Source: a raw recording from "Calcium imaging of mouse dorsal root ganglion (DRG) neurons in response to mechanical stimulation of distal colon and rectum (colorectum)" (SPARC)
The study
The authors keep DRGs connected to the colorectum ex vivo, in Krebs solution at 32–34°C, and record how sensory neurons respond to mechanical stimuli and then to chemicals perfused through the colorectum, and in which ganglia those neurons lie.

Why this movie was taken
It is one of many recordings, covering T12 to S1 ganglia, and was not chosen for what it shows. It films the L6 DRG of mouse 20200624 (female, 18.2 weeks, saline group). VGLUT2 neurons express GCaMP6f (brighter when calcium rises). Going by the file name, the stimulus is probably graded colorectal distension (15 to 60 mmHg); onset times are not recorded. Only a small share of a ganglion's neurons serve the colon. Top panel: widefield fluorescence, reduced in size. Bottom panel: the same field, aligned, showing each spot's rise over baseline relative to its surroundings (black none, white 4%), lightly smoothed. It hides field-wide changes; focus shifts, movement or debris can light it up, and rings or crescents are probably dust. 175 frames cover about 35 s (timing from this mouse's other recordings); one frame in 12 was kept, so brief events can be missed. Scale not recorded.

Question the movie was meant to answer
Do any neurons in this ganglion change their calcium signal during the recording, and if so, which and when?

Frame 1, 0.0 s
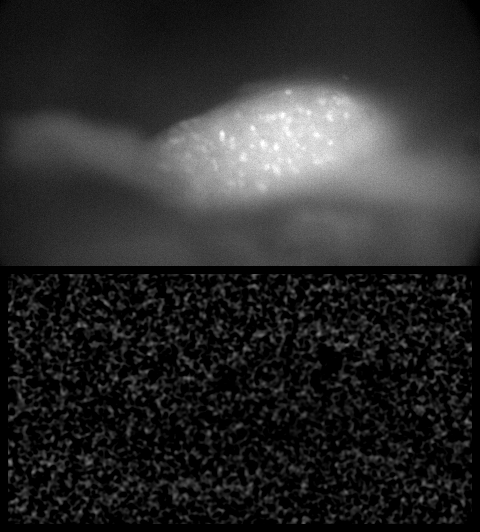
The L6 ganglion houses the cell bodies of sensory neurons, seen here as many small bright somata in an oval swelling that narrows into nerve or root at both ends. Each soma is pseudounipolar: one axon branch runs to a peripheral target, the other to the spinal cord. In colorectal afferents, stretch of the gut wall opens mechanically gated channels in the endings. If spikes follow and invade the soma, voltage-gated calcium channels open and GCaMP6f brightens, typically within a fraction of a second, then fades over a second or so after firing stops. Distension, the probable stimulus, would therefore test which few of these VGLUT2 neurons serve the colorectum; most L6 cells supply other tissues and should stay quiet.

At this moment no neuron shows a convincing calcium rise. The change map holds only fine mottling, as strong outside the ganglion as within it, so it is mostly camera noise. The bright somata are not necessarily active, since resting brightness also depends on GCaMP expression, resting calcium and depth in the tissue. A darker patch near the ganglion's upper edge sits below its local baseline, but one frame cannot tell a calcium difference from focus or movement. The ganglion is probably at rest, though the stimulus onset is unknown.

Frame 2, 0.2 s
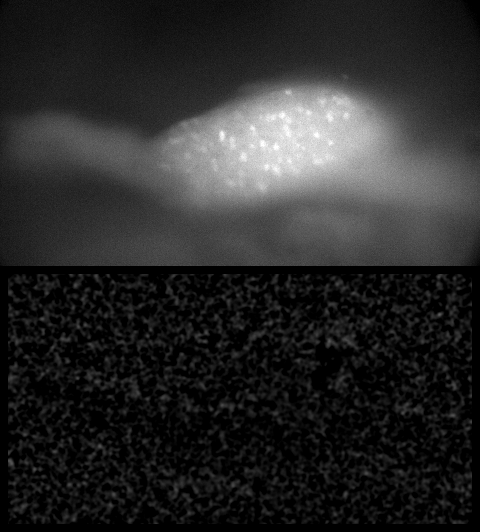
The L6 neurons remain quiet: none shows a calcium rise that stands out from the mottling, and the same somata sit in the same places at about the same brightness. GCaMP6f can begin to brighten within 0.2 s of a burst of spikes, so a strong volley reaching a soma early in this interval could already show. A single spike or weak firing could stay below the noise. The silence therefore fits either no effective stimulus yet or too little firing to detect.

The patch below baseline near the ganglion's upper edge persists, which makes pure camera noise less likely. It covers several somata and not one, and the ganglion itself holds still. If the baseline draws on the whole recording, cells here may simply hold less calcium now than they do on average, though a focus difference is not excluded. The mottling is fainter overall, inside and outside the ganglion alike, so it says nothing about neuronal activity.

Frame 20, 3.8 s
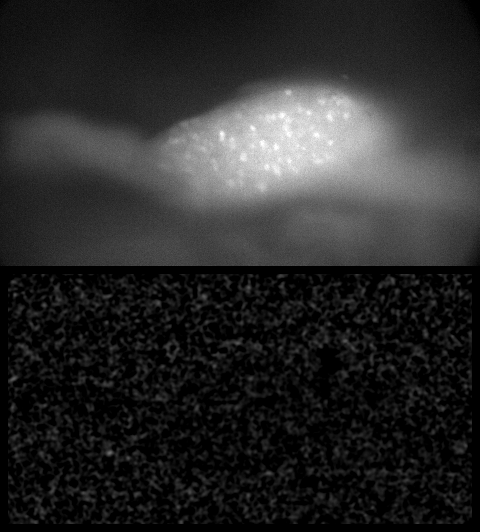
One L6 neuron near the ganglion's upper edge has probably fired briefly, while the others show no detectable response. Its soma brightens by about 3% at 2.0–2.6 s and is back at its earlier level by 3.0 s, a change that other bright somata do not share. So small a transient, over within a second, fits one or a few spikes, each admitting a pulse of calcium that pumps soon clear. The change map misses it because the cell lies inside the patch below baseline. The ganglion has not moved, so nothing shows that the gut is being stretched yet, and this firing is probably spontaneous.

No soma rises and stays up from one kept frame to the next. A sustained discharge, as slowly adapting colorectal afferents give to held distension in other recordings, should have done so, which argues against strong maintained firing so far. Other short bursts could have come and gone between kept frames. The flecks near the narrow end of the ganglion, clearest at about 0.4–2.4 s, lie outside the soma-filled region, so they are probably noise or debris.

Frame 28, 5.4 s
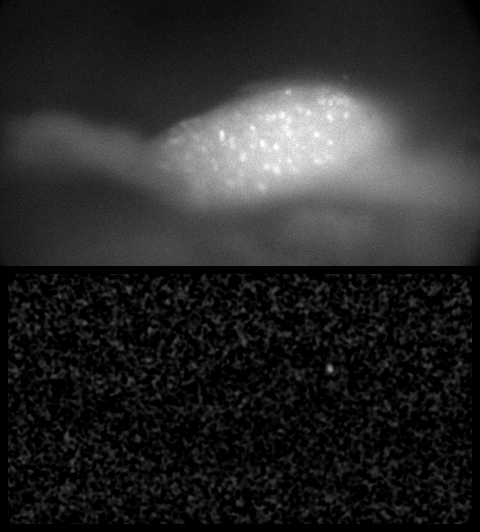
The L6 neuron near the ganglion's upper edge has begun to fire in earnest, the first clear sustained calcium rise of the movie. Its soma starts to brighten at about 4.0–4.4 s and is roughly 8% above its starting level by 5.4 s. In the change map it is a faint fleck at 4.8 s and clear by 5.2 s. Such a climb fits repeated spikes invading the soma and opening voltage-gated calcium channels. The neighbours stay quiet, as expected if few cells serve the colorectum.

From about 4.6 s the ganglion's two ends also shift slightly against each other, by far less than a soma's width, as if the attached gut had started to pull on it. That is probably the start of a distension step, although pressure is not recorded. The shift is much too small to produce this cell's rise. But the rise seems to begin slightly earlier, and the cell had already flickered before it, so stretch may be adding to spontaneous firing. The signal appears where the patch below baseline had been, which fits a baseline that includes this cell's later activity.

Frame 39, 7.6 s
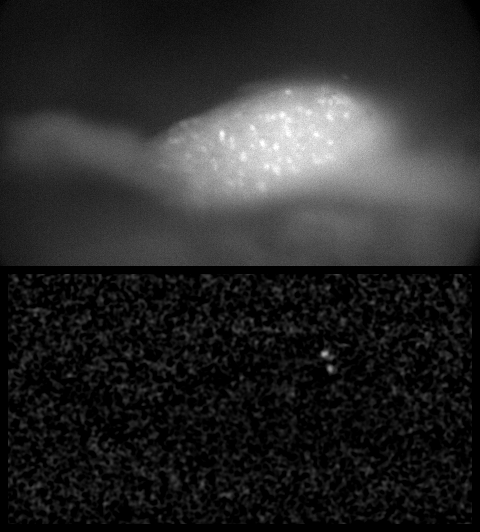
At least one more L6 neuron has probably been recruited beside the first, so firing now involves a small local group while the rest of the ganglion stays quiet. The first cell brightens further to about 6.0 s. A second soma-sized signal joins it from about 5.8 s, nearer the ganglion's edge, and is the brighter of the two by 7.6 s; a fainter patch between them could be a third cell or scattered light. This second rise begins within about a second of the ganglion starting to shift. A colorectal ending under newly raised wall tension would behave this way, with the delay reflecting its threshold or conduction time.

The first cell nearly fades from the change map at 6.8 s and returns by 7.2 s. Calcium clearance during a pause, then another burst, could explain this, as its soma stays a few per cent above its starting level. The second signal is a rise of about 6%, too large and too steady for the slight shift of the ganglion to account for. The persistence of both signals for over a second favours repeated firing over a single spike.

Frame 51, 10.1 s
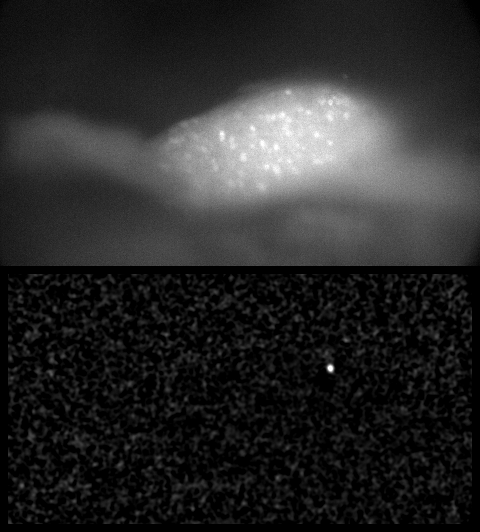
The first L6 neuron to respond has now fired a second, much stronger burst, while its neighbour nearer the ganglion's edge is falling silent. The first cell drops to a low level at 8.4 s, recovers by 8.9 s, is intense by 9.3 s and stays so through 10.1 s. Calcium pumps and buffers probably cleared part of the earlier load before denser firing drove renewed entry through voltage-gated channels. The sustained peak suggests spikes arriving faster than calcium is cleared.

From about 9.6 s the ganglion slips back toward its resting shape, roughly 5 s after it was first pulled. The second signal, steady until 9.3 s, fades just after this and is faint by 10.1 s, as a colorectal afferent would when a pressure step ends and its last calcium is cleared. The same group's published protocol holds each distension step for 5 s (PMC6513768), so one step has probably just finished. The second signal matches no clear bright soma and is probably a dim or deep cell. The first cell fires on past the release, so gut tension alone does not set its rhythm. No other neuron responds clearly.

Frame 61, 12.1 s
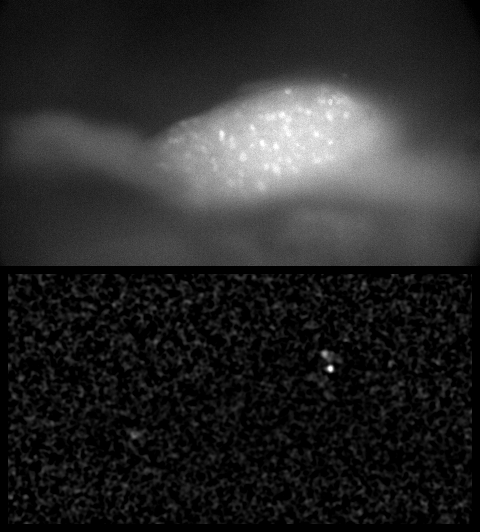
The first L6 neuron keeps firing, so its second burst has become a maintained discharge. Its soma stays well above baseline from 9.3 to 12.1 s, with only a shallow dip near 10.5 s and recovery by 10.9 s. Because GCaMP6f would fade within a second or so of the last spikes, new calcium entry must be repeatedly offsetting clearance. This firing spans an interval when the ganglion was released, so an after-discharge or ongoing spontaneous firing is probably part of it.

The ganglion is pulled again from about 11.2 s, in the same way as at 4.6 s and at least as far. The second signal, nearer the edge, was undetectable at 10.9 s; it returns at about 11.5 s and is clear by 12.1 s, again with a dimmer patch between it and the first cell. Its return to the same place just after a new pull fits a dim or deep colorectal afferent driven by a second distension step. The weak fleck beyond the ganglion's narrow end has flickered there since the start and is not part of this response. The other visible somata show no clear response.

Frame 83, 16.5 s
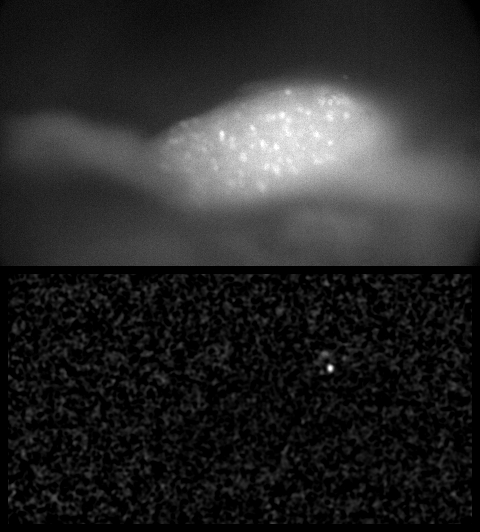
The first L6 neuron is still holding its calcium high, about 7 s after its second burst began, so its discharge is probably maintained. Its soma is brightest at 13.0–14.2 s, about 15% above its starting level, and has eased to about 10% by 15–16 s. That decline could be spike-frequency adaptation, as slowly adapting afferents show during held stretch in other work. Mitochondria releasing stored calcium could also stretch the plateau after a heavy spike load, so continuous firing is likely rather than proven.

The second signal, nearer the edge, stays up while the ganglion remains pulled and is fading by 16.5 s, just after the ganglion slips back at about 16.2 s. Pull and response have again lasted about 5 s, so two episodes now look like two steps of distension with a dim or deep afferent following both. A weaker, compact signal has joined on the opposite side of the first cell since about 12.7 s. It was absent during the first pull, so it could be another dim neuron with a higher threshold, although light scattered from the intense cell beside it is not excluded. The other neurons show no clear response.

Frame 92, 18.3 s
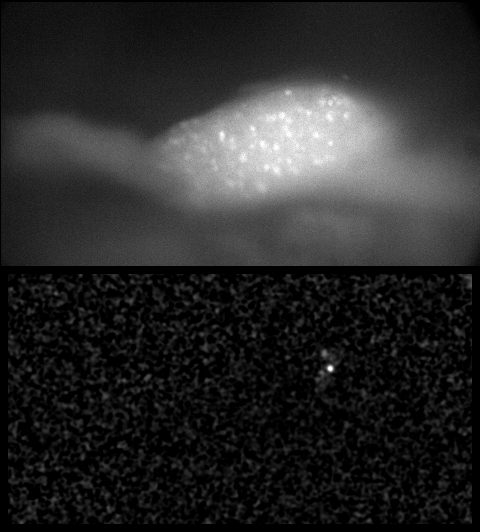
The first L6 neuron is still firing, but its discharge has probably slackened briefly and then strengthened again. After a short peak near 16.9 s its soma dims at 17.1–17.5 s, stays above baseline and is bright again at 18.1–18.3 s. Clearance would have outrun calcium entry during a short lull, before more spikes reopened voltage-gated channels. This rebound makes slow mitochondrial release a less likely sole explanation for the plateau.

The ganglion is pulled a third time from about 17.7 s, and the second signal, gone by 17.1–17.5 s, returns within about half a second. Its three onsets, near 5.8, 11.5 and 17.9 s, are about 6 s apart and each follows a pull on the ganglion. Regular 5 s holds with short gaps are what the group's published stepped distension of 15, 30, 45 and 60 mmHg would give (PMC6513768), so this cell is probably a stretch-driven colorectal afferent. The compact signal on the first cell's opposite side dims and returns with it, as shared drive would produce, though some scattered light may contribute. The other visible somata show no clear response.

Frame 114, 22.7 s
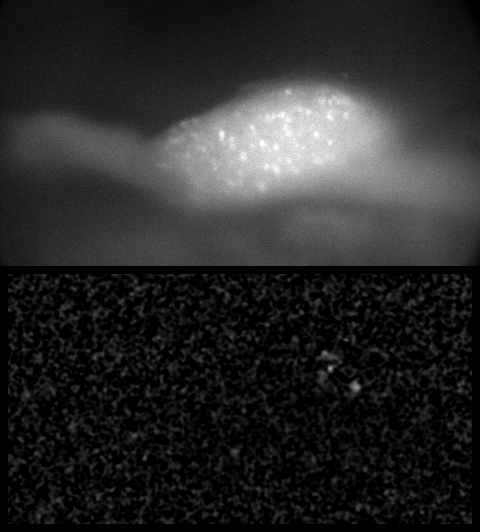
Activity in the L6 ganglion is now spreading beyond the first neuron, whose own discharge is probably weakening. Its soma fluctuates, bright at 19.7 s but dimmer near 20.5 s and 21.3 s, and by 22.7 s is well below its 18.3 s level though still above baseline. It declines while the ganglion is still pulled, so adaptation is a likely cause.

The second signal, nearer the edge, strengthens from 19 s, is brighter than the first cell at 20.5 s, and weakens toward 22.7 s, when the ganglion starts to slip back. Because it peaks while the first cell is dimmer, light scattered from that cell cannot explain it; a separate dim or deep neuron is the better reading. Its rise of about 7% is at least as large as in the first two pulls.

A third site, away from the edge, appears at about 21.1 s, climbs within half a second and then creeps up to about 3% through 22.7 s. It starts over 3 s into this pull, with no movement of the ganglion at that moment. It was silent during two weaker pulls, so a late-recruited, probably deeper afferent with a high threshold is likely, although no distinct soma matches it. Most visible neurons stay quiet.

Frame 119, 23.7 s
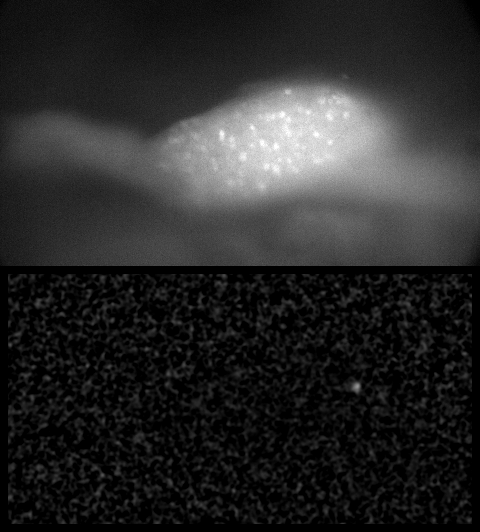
The ganglion has slipped back at about 22.7 s, and most of the responding neurons fall quiet within a second, so a third distension step has probably ended. The first L6 neuron holds through 22.9 s, weakens from 23.1 s and is lost from the change map by 23.7 s, with only about 3% of extra fluorescence left in its soma. The second signal and the compact one on the first cell's opposite side disappear at about the same time. Loss of wall tension would close the mechanically gated channels in all their endings together, leaving pumps and buffers to clear the calcium already in the somata.

The third site is the exception: it stays elevated from 22.7 to 23.7 s, with no clear decline. It therefore does not depend on light from the first cell, and a separate, probably deep neuron is better supported, though no distinct soma matches it. Firing on after the release would be an after-discharge, which can follow strong stretch, or a response to tension that has not fully gone. Other neurons stay quiet.

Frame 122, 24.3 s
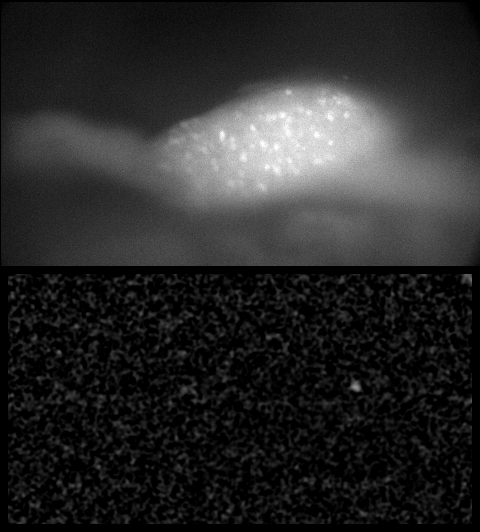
The third site is still the only place clearly above baseline in the L6 ganglion. It holds about the same level from 23.7 to 24.3 s, so it has now stayed up for roughly 1.6 s since 22.7 s without clear decay. If this is a neuron, GCaMP6f should have faded visibly by now without new calcium entry, so spikes are probably still arriving fast enough to balance clearance. The ganglion slipped back without changing this signal, so a tissue shift is an unlikely cause.

The first neuron shows no rebound. Its lull already exceeds the brief one at 17.1–17.5 s, which suggests that its discharge has really slackened. At about 24.1–24.3 s the ganglion is pulled again, a fourth time and on the same schedule as before, but no neuron has answered yet. A weak fleck toward the upper edge at 23.9 s does not persist, so it is not evidence of renewed firing.

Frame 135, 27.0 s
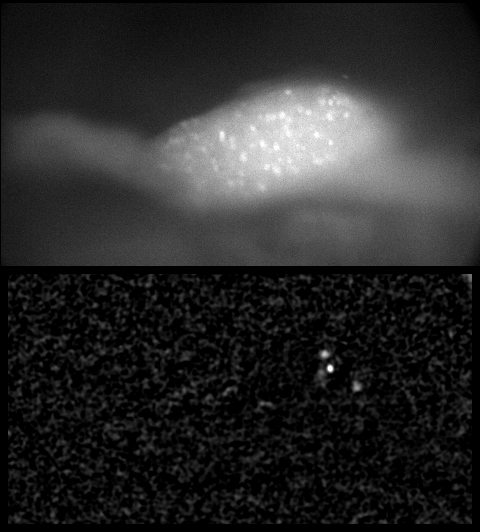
The ganglion is being pulled for the fourth time, further than before, and its responding L6 neurons have come back in sequence. The second site, nearer the edge, returns first, clear by 24.9 s and strong by 25.3 s. The compact signal on the first cell's opposite side returns with it from about 24.5 s. The first cell is then still below detection, so neither can be its scattered light, and both are probably separate dim or deep neurons. This timing fits the fourth and highest step of distension, although pressure is not recorded.

The first neuron is still undetected in the change map at 25.7 s, reappears at 26.1 s and is intense by 26.6–27.0 s, a rise fast enough for a dense burst reopening voltage-gated channels. Its quiet spell lasted about two and a half seconds. It lags the pull by nearly 2 s, much longer than its neighbour does, so it may have been less excitable after its long discharge, or be driven partly by something other than wall tension.

The third site peaks near 24.9 s and then persists at a lower level. The faint mid-ganglion streaks accompany the pull and are movement, not activity.

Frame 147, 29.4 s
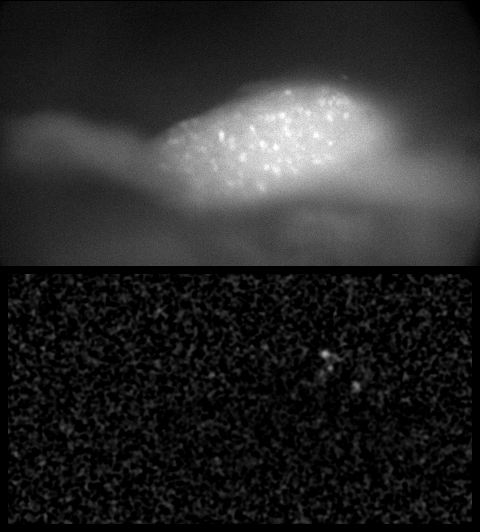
The first L6 neuron's renewed burst is ending, and calcium clearance is now outrunning entry as its firing slows. Its soma stays intense from 27.0 to 28.2 s, weakens by 28.6 s and is faint in the change map by 29.0 s, a fall over less than a second that fits GCaMP6f decay after dense spiking. At 29.4 s it is still above baseline, so sparse firing or residual calcium remains. The fall begins while the ganglion is still fully pulled, so adaptation or intermittent firing is more likely than the end of the stimulus.

The ganglion then starts to slip back at about 29.2 s, 5 s after this fourth pull began. The second site fades through 27.8–29.0 s and is clear again at 29.4 s while the first cell stays low, which again supports a separate dim or deep neuron. The third site persists with only modest fluctuation until about 29.2 s, so it does not follow the first cell's burst. The faint mid-ganglion streaks go as the pull is released, as movement would. No new neuron responds clearly.

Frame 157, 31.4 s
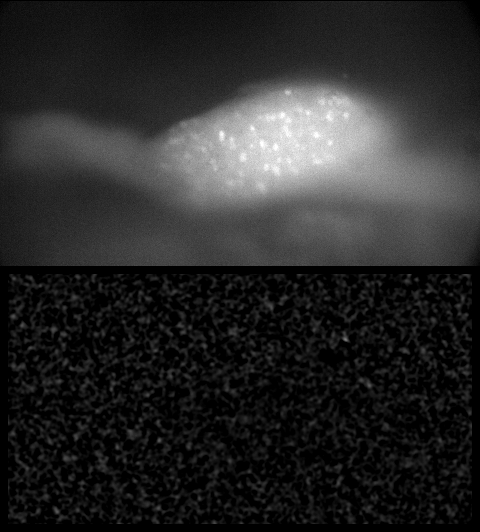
With the fourth pull released, the L6 neurons that responded go quiet, and the ganglion is returning toward rest. The third site drops away between 29.4 and 30.2 s, and the signal beside the first cell follows. The second site, nearer the edge, fades last and is gone by about 30.8 s. Such a decline is what GCaMP6f shows once spikes stop and pumps clear calcium. The first cell is lost from the change map by about 30.0 s, yet its soma still holds about 4–5% of extra fluorescence at 31.4 s, so its calcium is clearing slowly or sparse spikes continue.

These sites had followed different time courses, so their near-joint silence within about 1.5 s of the release fits loss of a shared drive, most simply the end of distension. Pressure is not recorded, but this was the fourth hold of about 5 s, as many as a stepped protocol would contain. The below-baseline patch seen at the start has returned around the first two sites, which supports a baseline that includes their activity. The small fleck near the edge at 31.4 s lies away from them by a speck that has flickered since the start, so it is not a response.

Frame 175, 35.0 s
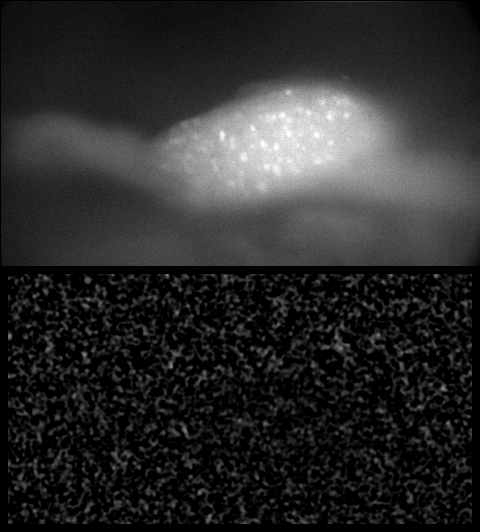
The L6 neurons that responded stay quiet to the end of the movie. The first cell's leftover calcium drains away more slowly than its neighbours', reaching its starting level by about 32.5 s, so it may have fired sparsely for a second or two after the last release. No other soma is recruited and the ganglion is not pulled again, which fits a stimulus that has finished. The below-baseline patch around the first two sites persists through 34.4 s, as expected if calcium there has returned to rest. At 35.0 s the mottling strengthens outside the ganglion too, so that is noise and not neuronal activity. The fleck at 32.6 s lies by the small speck just outside the ganglion and is probably debris.

Overall, one neuron clearly changed its calcium, flickering at about 2 s and active from about 4 to 23 s and 26 to 29 s. Two more sites probably also hold neurons, one following all four pulls on the ganglion and one recruited late in the third, and a weaker fourth site joined from the second pull. This sparse activity fits colorectal afferents answering four steps of distension. The steps are inferred from the ganglion's movement, and the first cell also fires outside them.

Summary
DRG neurons relay signals from peripheral tissues to the spinal cord. In colorectal afferents, wall stretch opens mechanically gated channels in the endings. If spikes invade the soma, calcium enters through voltage-gated channels and GCaMP6f brightens; pumps and buffers then return calcium to rest.

The ganglion was pulled slightly out of shape four times, at about 4.6–9.6, 11.2–16.2, 17.7–22.7 and 24.1–29.2 s, each time further. Published work from this group used 5 s steps of 15, 30, 45 and 60 mmHg (PMC6513768), so these pulls probably mark the distension steps. One soma near the upper edge brightened briefly at about 2 s, rose again from about 4 s, fluctuated strongly until 23 s, paused, fired again at 26–29 s and was back at its starting level by 32.5 s. A second site nearer the edge rose with every pull (about 5.8–10.3, 11.5–16.9, 17.9–23.5 and 24.5–30.6 s). A third, away from the edge, rose at 21.1 s and lasted until about 30 s. A weaker fourth, beside the first cell, joined from the second pull. Most other somata showed no response.

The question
The movie answers it largely. Yes, one neuron clearly changed its calcium; the 13.5 s frame shows it best, because the signal sits on a distinct soma that is then about 15% brighter. Two more sites very probably hold neurons: the second is visible at 7.6 s and the third at 24.3 s. They rise by about 7% and 3%, more than movement can explain, although no distinct soma matches either. The fourth site is less certain. Two other distension recordings of this ganglion show the second site rising with the later steps at nearly the same times, more weakly or not fully with the first, and the three main sites stay dark in the matching shear recording. Distension is therefore the likely cause for the second site, and probably the third. The first cell also fired before the first pull and between pulls. Pressure was not recorded, and brief events may be missed.

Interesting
1. The first and second sites are close neighbours, but only the second follows the steps. The first was active before them, fired through the first two gaps and lagged the fourth step by nearly 2 s. It may mix spontaneous firing with stretch, or tire after long discharge. The mismatch is fairly certain; its cause is not. Recording pressure with every frame, with a long unstimulated baseline, would separate the two. Gut contractions are a less likely cause if the bath held nifedipine, as in the group's published Krebs (PMC6513768).

2. The third site was silent until late in the third pull, then stayed up through the gap before the fourth. It could be a high-threshold afferent with an after-discharge. A similar late start, at about 21 s, appears in one other distension recording, so I am fairly sure of the timing but less sure of the threshold. Randomised pressure steps with optical sectioning would test this.

3. None of the three main sites answered mucosal shear in the matching recording, whereas another cell in the ganglion lit up there. They could be muscular afferents, which respond to distension and not to shear (PMC6513768). This rests on one shear run. Repeating both stimuli in alternation at one focal plane would test it.

